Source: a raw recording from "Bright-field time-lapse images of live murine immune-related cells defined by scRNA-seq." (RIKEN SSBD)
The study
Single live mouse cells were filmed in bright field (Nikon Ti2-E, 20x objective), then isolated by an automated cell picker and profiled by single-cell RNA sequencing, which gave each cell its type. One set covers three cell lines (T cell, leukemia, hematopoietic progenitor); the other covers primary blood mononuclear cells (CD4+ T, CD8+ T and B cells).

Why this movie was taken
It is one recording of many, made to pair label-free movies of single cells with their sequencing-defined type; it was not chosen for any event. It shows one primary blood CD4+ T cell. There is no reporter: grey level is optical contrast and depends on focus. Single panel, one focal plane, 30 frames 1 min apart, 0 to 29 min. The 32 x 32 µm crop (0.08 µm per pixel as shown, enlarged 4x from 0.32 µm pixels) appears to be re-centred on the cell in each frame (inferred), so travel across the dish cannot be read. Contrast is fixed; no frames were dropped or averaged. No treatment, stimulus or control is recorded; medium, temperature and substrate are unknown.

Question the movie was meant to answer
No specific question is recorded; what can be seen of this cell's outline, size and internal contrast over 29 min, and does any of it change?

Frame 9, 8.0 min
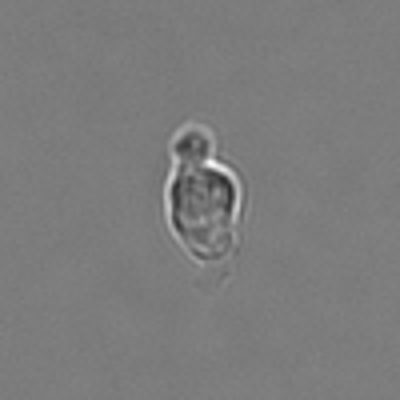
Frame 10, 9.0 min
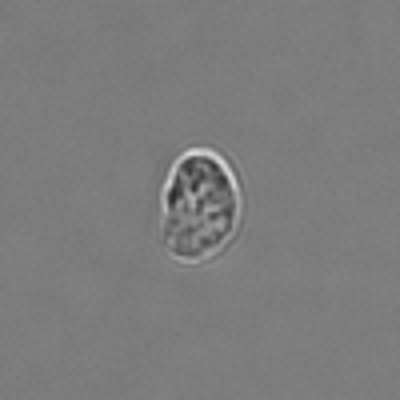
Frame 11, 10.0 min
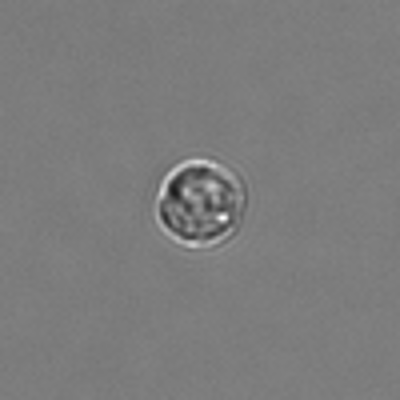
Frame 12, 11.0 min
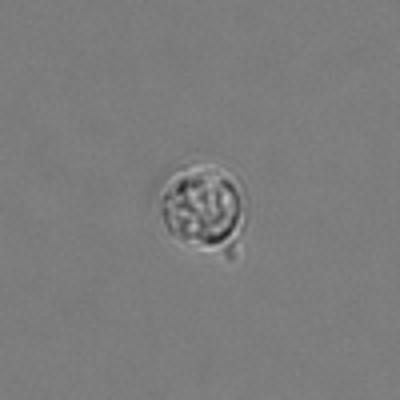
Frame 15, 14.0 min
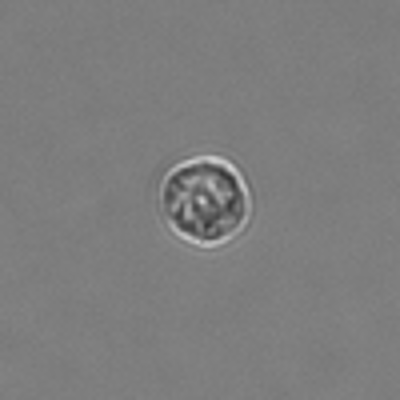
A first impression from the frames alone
The cell takes a hand-mirror shape twice, 15 min apart, with the knob trailing and facing nearly the same laboratory direction each time. Seen: at 8 and 23 min a dark knob sits beyond a neck, on nearly the same side of the field both times, while the opposite tapered end leads (displacements from the notes). Between these frames the cell is mostly round and its interior pattern is rearranged every minute. Established: polarised lymphocytes put a uropod at the rear. Inference: if the cell really tumbles between episodes, it cannot simply keep an internal axis, so an outside cue such as flow, drag on a weak adhesion or a chemical gradient may re-impose it. Alternatively, a hidden polarity axis survives through the round phases, which would contradict the tumbling reading. Two events could still align by chance.

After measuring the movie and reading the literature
T cell's knob twice trails its steady drift
One blood T cell twice put out a knob on the same side, 15 minutes apart, and that side was the trailing end of a steady one-way drift shared by all six cells examined, so something in the dish may explain the repeat, although whether the drift causes it was not tested.

First, the limits: flow was not measured, attachment was not imaged, and the repeat rests on two events in one cell. What makes the directions agree is untested.

What is seen is clear. The cell is round for most of half an hour and twice becomes a hand-mirror, at 8 min (aspect ratio 1.74, 11.8 µm long) and 23 min (2.32, 14.3 µm), each with a dark knob beyond a neck, each relaxing through an ovoid. The knob points at -102 degrees both times. Re-centring the crop cannot create a neck, and the frames are neither averaged nor dropped.

Travel can be recovered despite the re-centring. A faint background texture registers between all 29 frame pairs, with 28 of 28 two-step closures in this movie. It belongs to the camera: mosaics of two plates match at r 0.80. Relative to the camera the cell moves 46 µm right and 117 µm down, largely while round (68 degrees in 23 steps away from the elongated frames). Both knobs trail the net path within 9 degrees.

Six of six cells, three types on four plate labels, move into this same quadrant, 53 to 84 degrees. One T cell stops while another with the same plate label continues, arguing against stage creep. So a lab-fixed directional influence exists during the round phases, which supports half of the first reader's inference. Slow medium flow or tilt is my guess at its nature.

That this drift sets the knob is much weaker. Eight elongation episodes in three cells lean along net drift (p 0.010), less against the local step (0.035 in, 0.091 out), and the B cell alone is not significant (0.13). Polarity does not repeat: the one other elongated T cell has its narrow end downstream, and a bleb on this cell at 11 min also points downstream. Drift just before the first knob was 35 degrees off. The cell nearly stopped after the second event (0.7 µm) but moved 4.8 µm after the first.

My estimate of drag, about 0.01 pN, could turn an elongated pivoting cell but not deform one. A brief rear catch with passive swing is the leading account at about 35%; chance is close behind at about 30%. The tumbling argument stays open: no rotation can be followed at one-minute sampling.

Rear-adhered T cells moving downstream are known under imposed flow, and naive T cells adhere intermittently. The probable source paper could not be read. The useful lesson is modest: headings in these six movies share a drift that should be subtracted.

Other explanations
1. Chance (about 30%). Both knobs within 12 deg of upstream: p about 0.004; tip-to-tip within 5 deg: about 0.03; both computed after looking. The contrary protrusions favour this.

2. Active crawling or swimming with a rear uropod (about 20%). For: trailing knob; naive T cells not adhering move at 6.2 µm/min (PMC10562802). Against: round cells of three types share the direction; the cell nearly stops after its most polarised frame.

3. Another dish-wide cue such as a chemical gradient (about 8%). None recorded; it should not carry round cells.

4. Axis kept inside the cell through the round phases (about 5%). Not excluded: the interior shows no traceable orientation at 1 min, but focus and projection can cause that.

5. Artefact (about 2%). Motion blur at these speeds is negligible for ordinary exposures (exposure not recorded); re-centring cannot make a neck; threshold does not matter. Stage motion or tilt as the source of drift would leave the shape real.

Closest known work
Nearest opened: PMC10651737 (passages), a review citing Hornung 2020 and Valignat 2014: on VCAM-1 under flow T cells are rear-adhered and front-detached and go downstream; on ICAM-1 a free uropod acts as a wind vane and cells go upstream. Same: rear on the upstream side while moving downstream. Different: imposed shear, coated surfaces, sustained crawling. Left as new: only a possible instance at incidental drift of about 5 µm/min, in one cell.

PMC6527389 (opened, passages): CD4+ T cells go downstream on VCAM-1, upstream on ICAM-1 at 100 per s; imposed flow.

PMC10562802 (opened, passages): naive human T cells alternate adherent (14.2 µm/min) and non-adherent (6.2 µm/min) states; chemokine was added there.

PMC11081631 (opened, passages): same picking system, different cells.

PMC4928115 (abstract only): rear tethers in rolling neutrophils at high shear. PMC7010256 (abstract only): 10-38% of cultured CLL cells polarise spontaneously. PMC3552278 (Valignat 2013): unavailable.

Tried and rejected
Background as substrate reference: rejected, camera-fixed. Dust particle and blurred spots as flow tracers: rejected; the particle moves with the camera-fixed texture. Search window of 25 px missed two jumps, repaired with 70 px. Frame-level alignment p 0.0001 (n=13 frames): rejected as pseudoreplicated; episodes used (p 0.009-0.010). Automatic tip of plate5_71 frame 12 (167 deg from drift): rejected by eye, the narrow end is downstream. Tips in ovoid frames 10 and 25 point downstream but have no neck. Shared step fluctuations within a plate: r 0.46 (7 steps) and -0.05, no support.

